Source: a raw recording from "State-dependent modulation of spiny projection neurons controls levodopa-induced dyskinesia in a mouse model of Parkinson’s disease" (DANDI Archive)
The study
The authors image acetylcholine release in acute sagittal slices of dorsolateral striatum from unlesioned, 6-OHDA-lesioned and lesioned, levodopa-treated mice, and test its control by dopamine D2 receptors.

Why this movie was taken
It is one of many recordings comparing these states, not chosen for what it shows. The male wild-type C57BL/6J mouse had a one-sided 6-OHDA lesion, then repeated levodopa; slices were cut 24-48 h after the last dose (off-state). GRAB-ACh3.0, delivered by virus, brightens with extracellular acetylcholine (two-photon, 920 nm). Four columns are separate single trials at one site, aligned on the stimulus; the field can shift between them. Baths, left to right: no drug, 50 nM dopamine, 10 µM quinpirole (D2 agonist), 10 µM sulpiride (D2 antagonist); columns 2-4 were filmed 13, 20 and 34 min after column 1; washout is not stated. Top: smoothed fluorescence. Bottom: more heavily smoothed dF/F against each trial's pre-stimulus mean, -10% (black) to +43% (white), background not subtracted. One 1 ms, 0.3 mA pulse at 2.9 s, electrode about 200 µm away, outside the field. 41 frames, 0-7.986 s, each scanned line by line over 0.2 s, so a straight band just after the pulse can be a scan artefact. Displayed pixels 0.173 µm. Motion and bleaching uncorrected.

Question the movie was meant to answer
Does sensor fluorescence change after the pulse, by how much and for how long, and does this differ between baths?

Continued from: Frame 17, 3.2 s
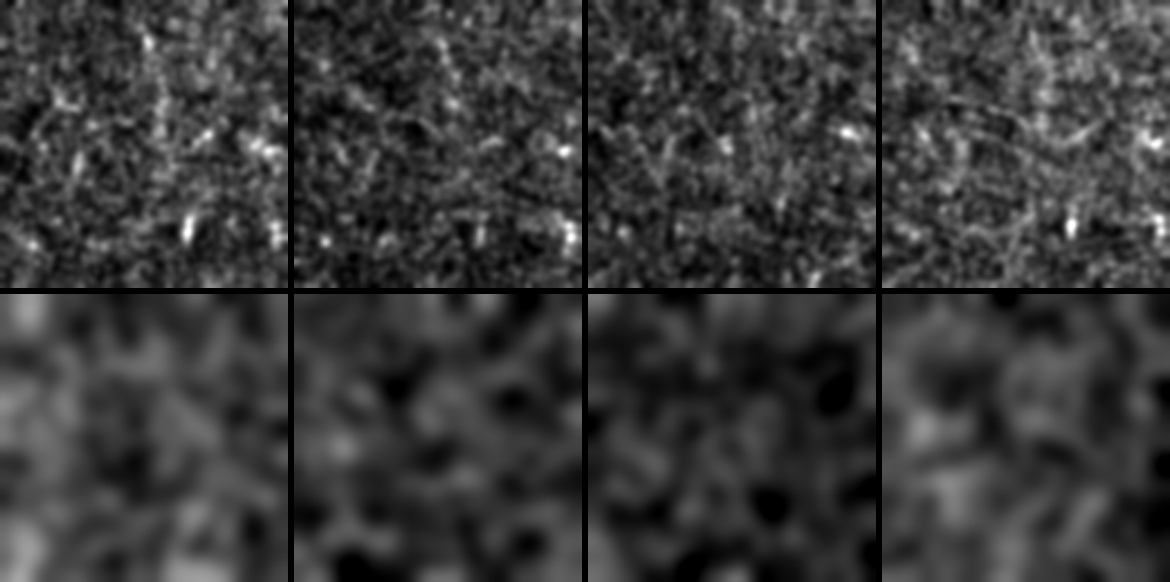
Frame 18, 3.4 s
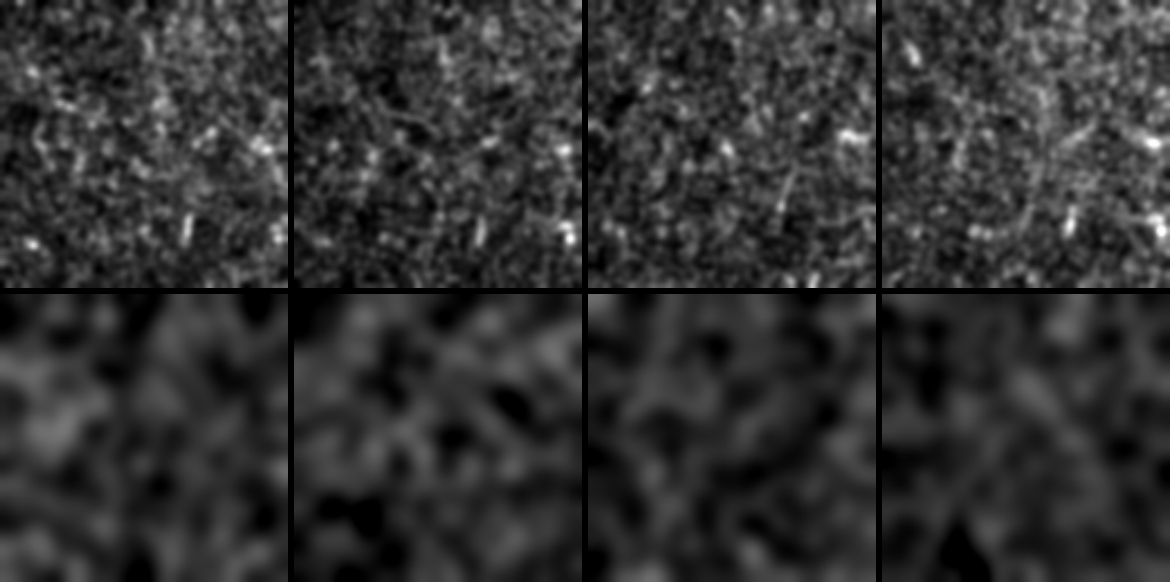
Extracellular acetylcholine has returned close to resting levels about half a second after the pulse. Under sulpiride, the neuropil has lost the rise it still carried at 3.2 s, and its dF/F map is back to dark mottling. Without drug, the field is still about 2.5% above its last pre-pulse scans, mainly as a soft pale area toward the early-scanned side. This could be the tail of sensor unbinding, but it is no larger than pre-pulse fluctuations.

With D2 receptors blocked, the signal falls at least as fast as without drug. The size of the release therefore differed more clearly between baths than its clearance, as expected if D2 receptors act on release while acetylcholinesterase ends the signal. The rapid return in both also suggests one brief volley of release, without sustained firing directly afterwards.

Dopamine and quinpirole show only mottling, so no delayed release has appeared. Cholinergic interneurons commonly pause after synchronous excitation, but in dyskinetic mice 24 h after levodopa this pause was reported to be absent after thalamic input [PMC12187130]. The dark patches under sulpiride are too local and noise-like to show one here.

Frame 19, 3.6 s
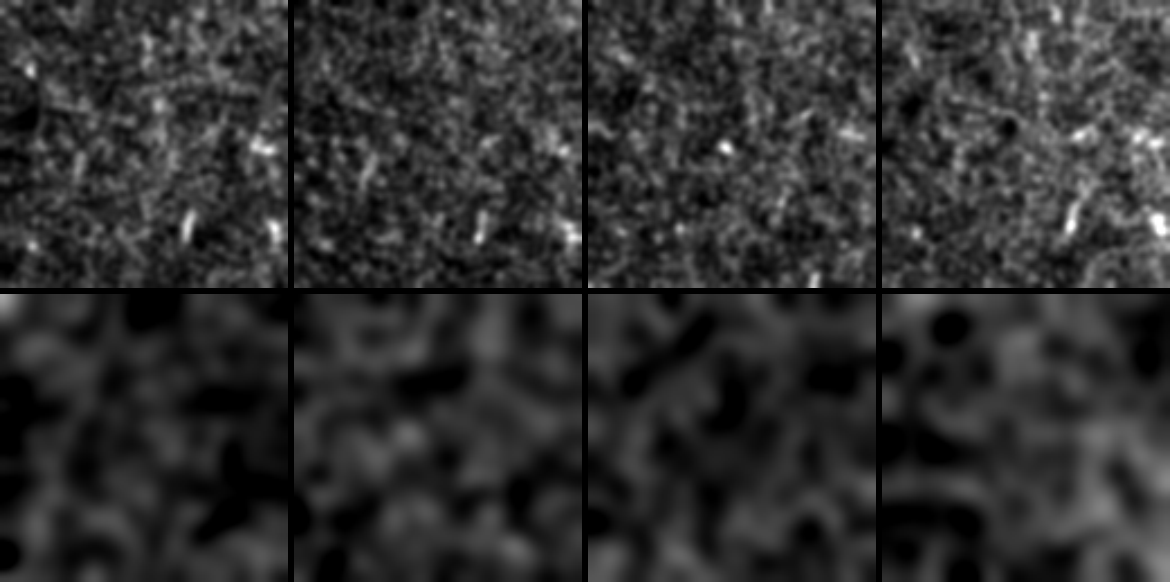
Acetylcholine is now back at resting level without drug, about 0.7 s after the pulse. The soft pale area left at 3.4 s has gone, and the neuropil has returned to dark mottling, so that area was either the last of the sensor's unbinding or noise. The dark patches do not establish a dip below baseline, because similar ones occurred before the pulse. Dopamine and quinpirole remain mottled, with no late release.

Under sulpiride, a pale area more than 10 µm across has appeared on the late-scanned side of the field, where a short sensor-rich process looks longer and neighbouring spots look brighter, while the early-scanned side is dark. Line averages climb from about 3% below the resting level in the first lines to 3-6% above it in the last. A new release beginning partway through this scan would produce just this split, and D2 blockade could permit it. A local fluctuation on that side would look similar, although the sensor-rich landmarks as a whole have not sharpened or blurred, which argues against a focal change. One scan cannot settle this, and the area should not be counted as a prolonged response, because the evoked signal had already ended at 3.4 s.

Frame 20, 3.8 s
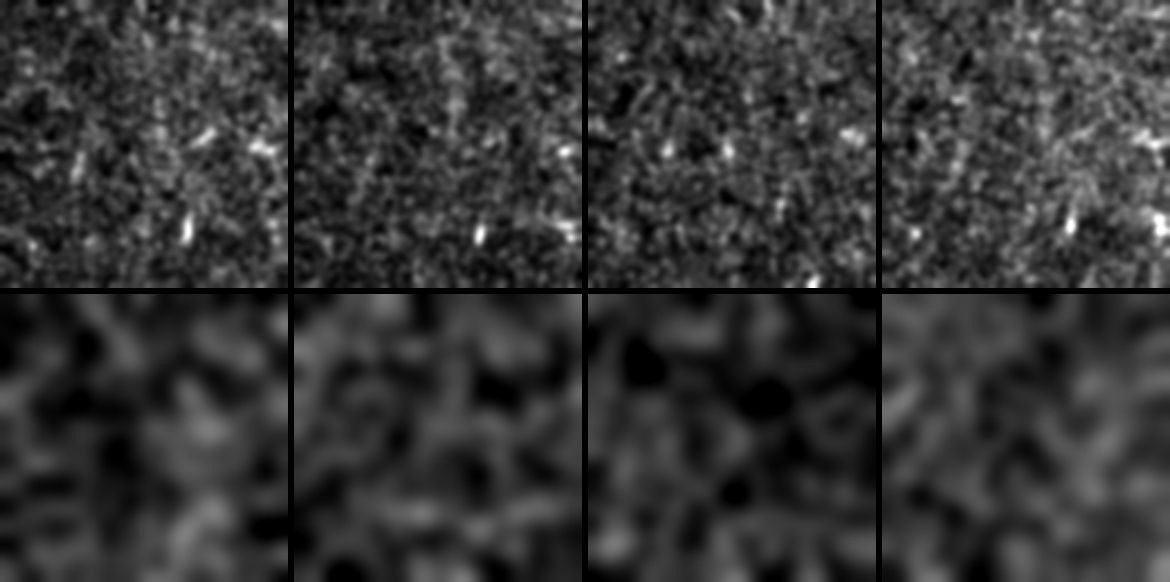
A small second release of acetylcholine probably occurs under sulpiride, about 0.9 s after the pulse. The whole neuropil is evenly pale, about 4% above its last pre-pulse scans, in every part of the field. That is well beyond the roughly 1% by which settled scans usually vary, and about a quarter of the evoked rise. The lift continues from the late-scanned side seen at 3.6 s, as it would if release began late in that scan. The contrast of the sensor-rich landmarks is unchanged, so a shift of focus is unlikely, even though the local short process and spots that brightened at 3.6 s have dimmed again.

Without drug, the field has also risen, by about 2.5%. Its pale patches lie around two short processes in the late-scanned part, where line averages reach 7-9% above rest. A brief release could do this, but with only part of the field lifted it is less certain. Dopamine is up by less than 2%, barely above its fluctuations, and quinpirole not at all. This resembles the evoked order, so D2 receptors may restrain the delayed release too. Interneurons firing again after their first volley are a likely source, but this movie does not show their spikes. The dark spots in quinpirole are too local to suggest a pause in firing.

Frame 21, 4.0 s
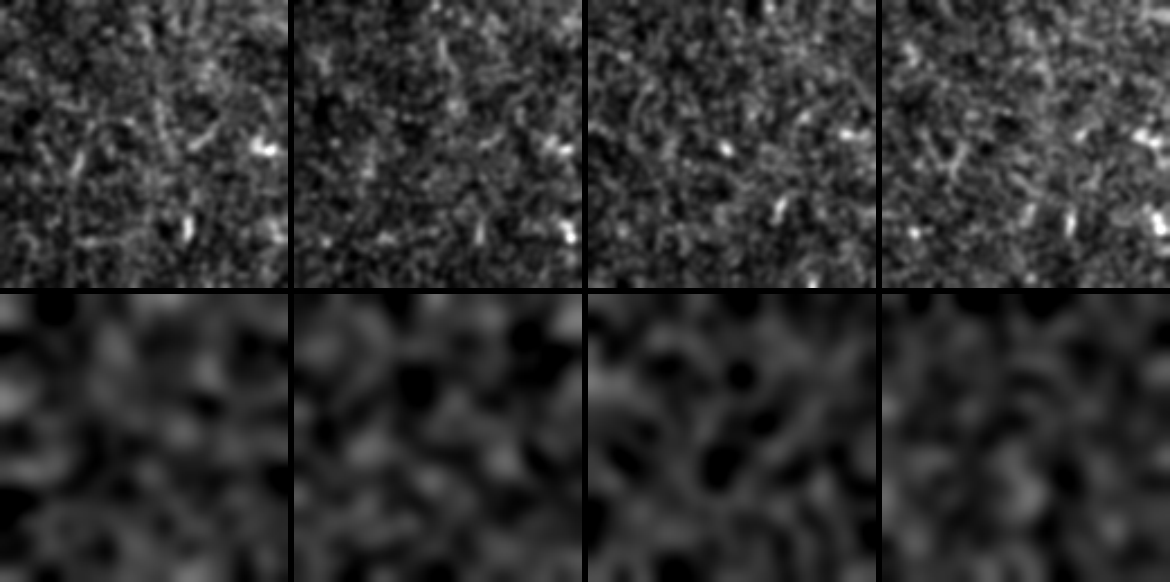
Extracellular acetylcholine is back near resting level in every bath about 1.1 s after the pulse. Under sulpiride, the even lift seen at 3.8 s has gone within one scan and the neuropil is mostly dark again, apart from one small pale patch. So quick an end suits a brief second release followed by rapid hydrolysis, and it weakens the possibility that D2 blockade had left tonic acetylcholine raised after the evoked release.

Without drug, the pale patches around the two short processes have faded, and the field keeps only about 1% of its rise, no more than noise. Several thin processes now stand out more clearly there without a matching dF/F rise around them, so photon noise or a slight focal change explains them better than transmitter binding to the sensor. In dopamine, one short process dimmed while spots near the field edge brightened. In quinpirole, a bright spot faded as a short process sharpened. Such opposite changes within one trial do not suggest a shared cholinergic signal, and neither bath shows late release escaping D2 control.

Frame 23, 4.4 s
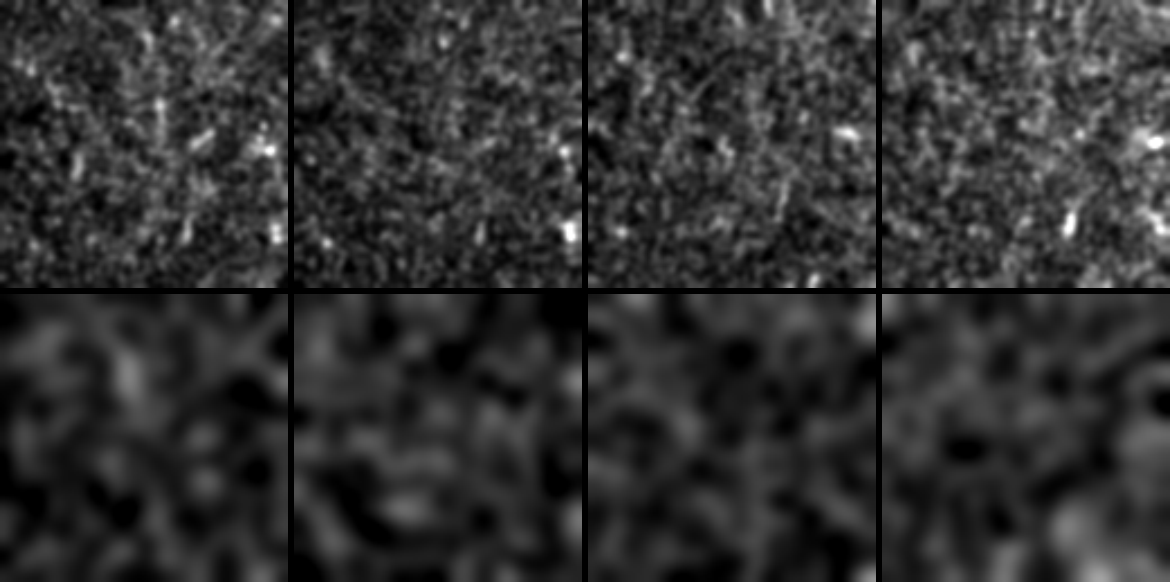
Extracellular acetylcholine stays near resting level in most baths, about 1.5 s after the pulse, and no further rise fills the whole field.

Under sulpiride, a pale area more than 10 µm across has appeared within one scan around a short sensor-rich process that also looks brighter, and the field average is up by about 2%. Spontaneous release from a local arbor, freed from D2 restraint, is possible, and the lift lies mainly in the late-scanned lines, so a release starting partway through the scan could also look like this. But a bright accumulation near the same side has dimmed, and the rest of the neuropil remains mottled, so a small focal change or noise is at least as likely. The same region also brightened at 3.6 s, which makes it worth watching, but one scan does not prove an active site.

Without drug, one small elongated patch is paler, but no newly bright process lies directly beneath it. Dopamine and quinpirole show only shifting mottling, and sensor-rich structures in both brighten and fade independently, giving no sign of delayed release escaping D2 control.

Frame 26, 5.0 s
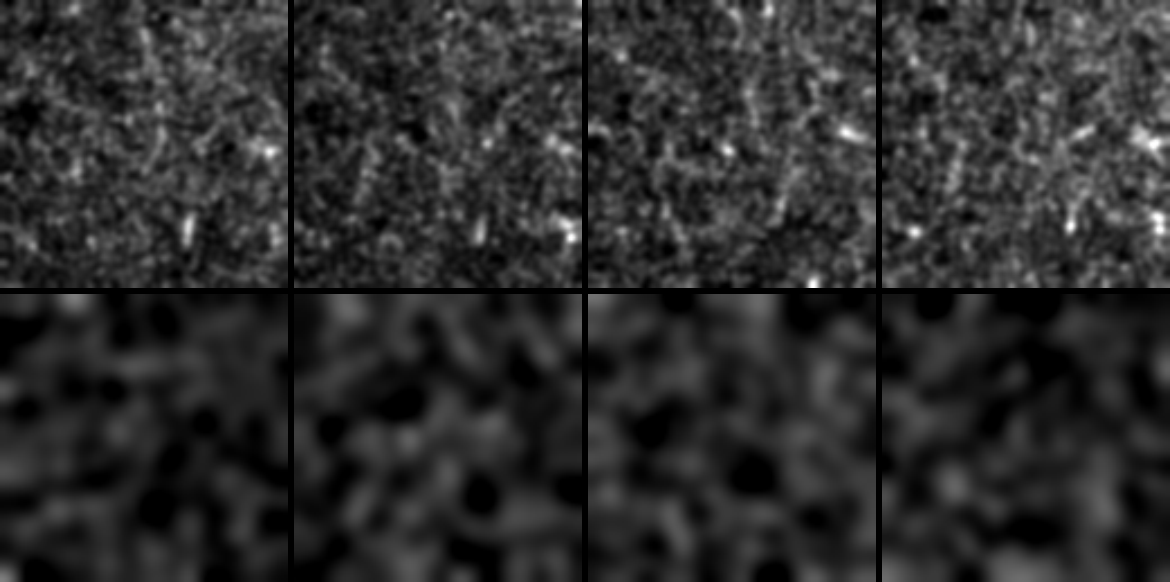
Extracellular acetylcholine remains near resting level in every bath about 2.1 s after the pulse, and no new field-wide rise has followed since 3.8 s. Under sulpiride, the pale area seen at 4.4 s had largely gone by 4.6 s. A weaker patch lies beside the same short process at 5.0 s, but the neuropil between did not stay raised, and the field average is now slightly below its pre-pulse level. Brief repeated release there cannot be excluded, because clearance is fast, but focus or noise explains it as well, and the field gives no sign that D2 blockade sustains release.

Under dopamine, a small pale spot at 4.8 s was gone by 5.0 s, when a thin process became distinct. A matching process is visible under sulpiride, which suggests much the same neuropil is being sampled in both. Several processes have also sharpened in quinpirole without a field-wide dF/F rise, so these changes do not show late release escaping D2 control.

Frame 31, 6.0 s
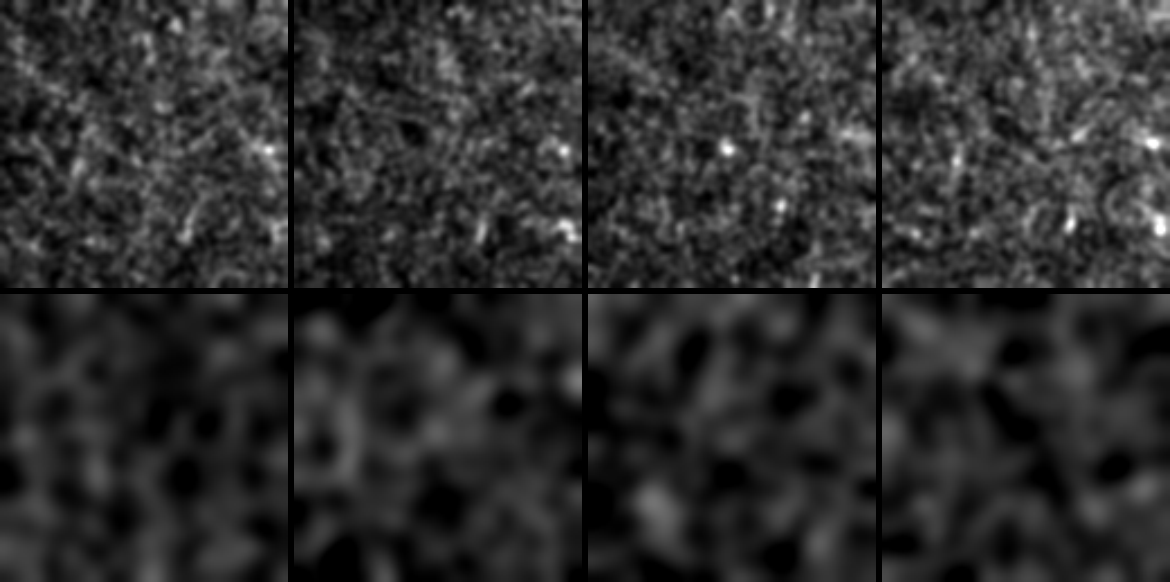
Extracellular acetylcholine stays near resting level in every bath through 6.0 s, about 3.1 s after the pulse, with no further field-wide release. Under sulpiride, the weak patch beside the short process was gone by 5.2 s and the process itself persisted. Repeated release there therefore gains no support, and D2 blockade still shows no sign of sustaining release.

In quinpirole, pale patches appeared in the same half of the field at 5.4, 5.6 and 6.0 s, but at shifting places, so they do not mark one active release site or escape from D2 restraint. Without drug, a pale patch near a short sensor-rich process at 5.8 s had faded by 6.0 s. Spontaneous release could be this brief, but similar patches occurred before the pulse.

A short bright process dimmed without drug and another in quinpirole, while nearby bright spots persisted. Small focal changes or noise explain this better than a fall in tonic acetylcholine.

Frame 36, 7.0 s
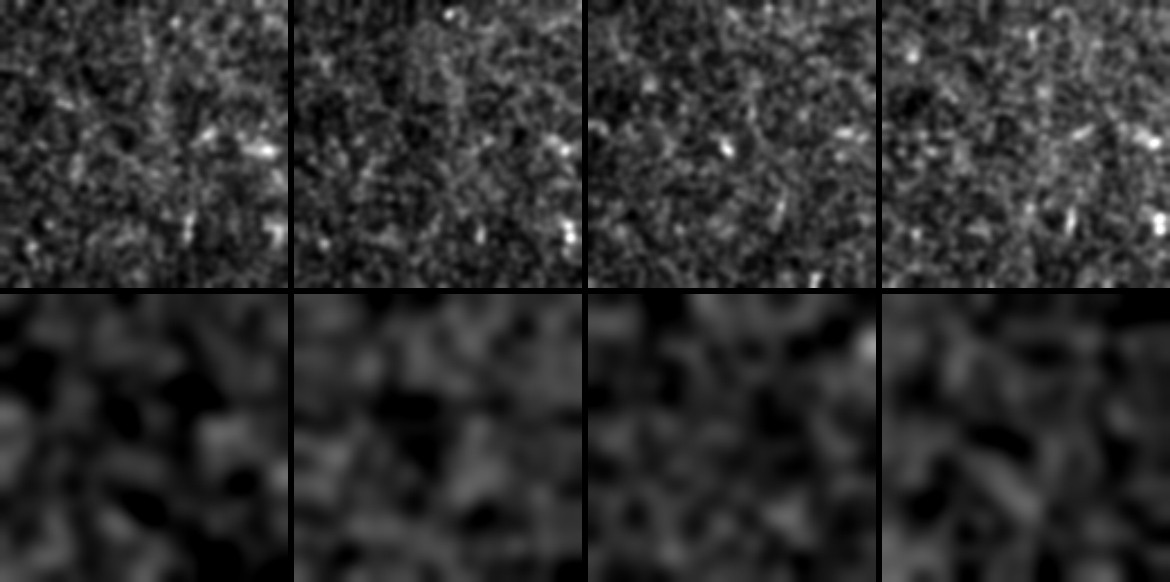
Extracellular acetylcholine stays near resting level through 7.0 s, about 4.1 s after the pulse, with no further field-wide release in any bath. Under dopamine, much of the neuropil looks slightly paler from 6.4 s onward, by about 1% on average. A small tonic rise is possible, but the lift is uneven and no larger than that trial's other fluctuations, so slow focal drift or noise could equally produce it. It is not evidence of D2 restraint weakening.

In quinpirole, a pale corner recurred between 6.2 and 6.8 s, then weakened. Repeated local release cannot be excluded, but a structure slipping in and out of the plane at the field edge is likelier. A central bright spot also faded around 6.6-6.8 s and returned by 7.0 s, again suggesting focus or noise.

Without drug, a pale patch at 7.0 s lies by sensor-rich processes that have also brightened, but one scan cannot distinguish local release from focus. Sulpiride shows only a new pale streak, with no sustained release.

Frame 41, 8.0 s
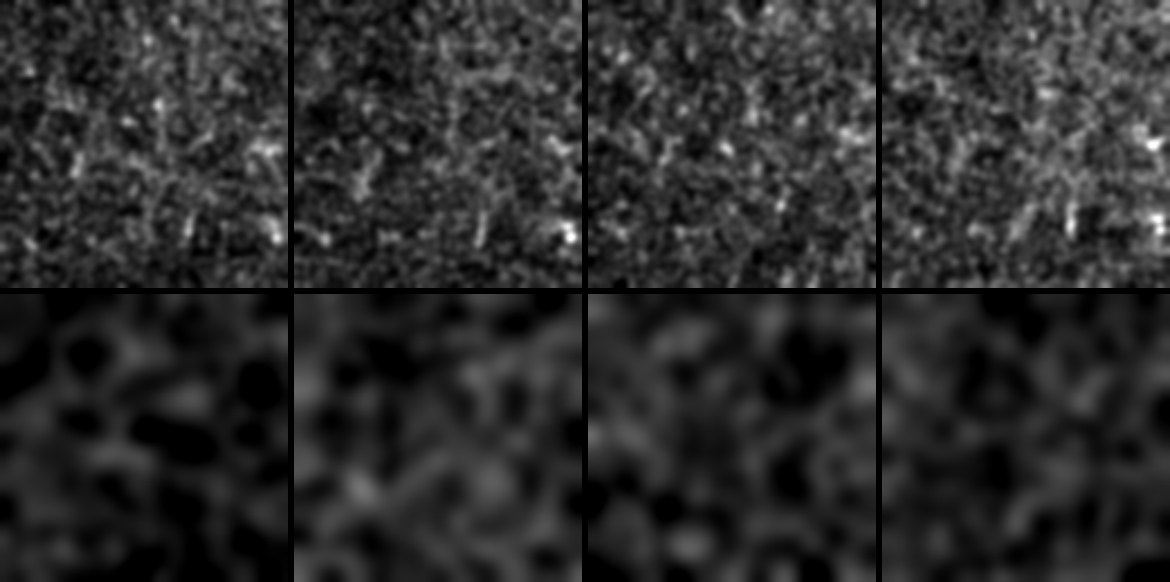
Extracellular acetylcholine ends the recording near resting level in every bath, about 5 s after the pulse, with no further release. Under dopamine, the neuropil darkened at 7.2 s, paled at 7.4 s and then returned to mottling, so the slight lift noted at 7.0 s was not a sustained tonic rise. The no-drug patch and the sulpiride streak were both gone by 7.2 s. Another no-drug patch, at 7.6 s, lasted one scan.

The response at 3.0 s dominates: one brief volley, largest without drug, about 60% as large in sulpiride, a third in dopamine and at the noise limit in quinpirole, mostly cleared within half a second. A much smaller lift at 3.8 s, convincing only in sulpiride, was probably a second release. Because evoked release reappeared under sulpiride, after the quinpirole trial, simple rundown does not explain its near-absence there. D2 receptors that can still curb release after lesion and levodopa explain it better, and sulpiride may partly have reversed lingering agonist. Single trials and quinpirole's shifted plane keep this provisional.

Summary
Cholinergic interneurons supply most striatal acetylcholine through dense axonal arbors. D2 receptors on them are known to restrain release, and acetylcholinesterase ends the signal. Over the first 1.6 s, GRAB-ACh3.0 dimmed by 8-10% in all four baths alike, probably from its exposure to the laser, and then levelled out before the pulse.

The pulse at 2.9 s probably excited cholinergic axons directly. In the scan at 3.0 s, the field brightened by 27% without drug, 17% in sulpiride and 9% in dopamine, but only about 1%, at the noise limit, in quinpirole. The signal fell with the same time constant, about 0.15 s, in the three baths that responded. Sulpiride and dopamine were near baseline by 3.4 s and no drug by 3.6 s. At 3.8 s the whole sulpiride field rose again by about 4% for one scan, and the no-drug field rose partly, by 2.5%, so a small second release is likely. No further field-wide rise was clear through 8.0 s. The pattern fits a short volley of release, sized by D2 receptors that still work after lesion and levodopa, while clearance is left unchanged.

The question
Largely answered for these trials. Fluorescence rises after the pulse by 27% (no drug), 17% (sulpiride), 9% (dopamine) and about 1% (quinpirole, not separable from noise), measured as field averages over the scan at 3.0 s against the last five scans before it. The earliest responding lines reach about 43, 27 and 15% in the first three. Scan-to-scan noise is below 1%. A quarter of each rise remains at 3.2 s and nearly all is gone by 3.4-3.6 s. Unsubtracted background makes these values too low. Four other lesioned slices in the dataset, two of them from levodopa-treated mice, show the same suppression: 50 nM dopamine leaves about 20-35% of the no-drug rise, quinpirole 10% or less, and sulpiride brings much or all of it back. This strengthens a drug cause over chance, but fixed bath order, unstated washout and quinpirole's shifted plane still limit attribution.

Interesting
1. A small delayed release about 0.8-0.9 s after the pulse, in sulpiride and perhaps no drug. Similar bumps follow the pulse in some no-drug or sulpiride trials of other slices, one of them unlesioned, but not clearly with D2 agonist. Interneurons firing again after the first volley may cause it. In dyskinetic mice off levodopa their usual pause was reported lost [PMC12187130], which could allow early refiring but would not explain the unlesioned slice. Moderate confidence for the sulpiride lift, low for its cause. Test: many repeats with simultaneous interneuron recordings and a mutant sensor that cannot bind acetylcholine.

2. Even between evoked events, the whole field fluctuates more without drug and in sulpiride (about 1.0%) than in dopamine or quinpirole (about 0.6%), where 0.5% is expected from noise. Spontaneous, partly synchronous release held down by D2 receptors would explain this, though slow drift could contribute. Low to moderate confidence. Test: long unstimulated recordings with and without sodium-channel block.

3. Sulpiride restored 62% of the response but did not exceed no drug, whereas in the one unlesioned slice examined it raised the response about fourfold. Little endogenous dopamine may remain here to restrain release, or residual quinpirole and rundown may have limited recovery; one other levodopa slice did slightly exceed no drug. Low to moderate confidence. Test: sulpiride first in fresh slices, with verified lesions.

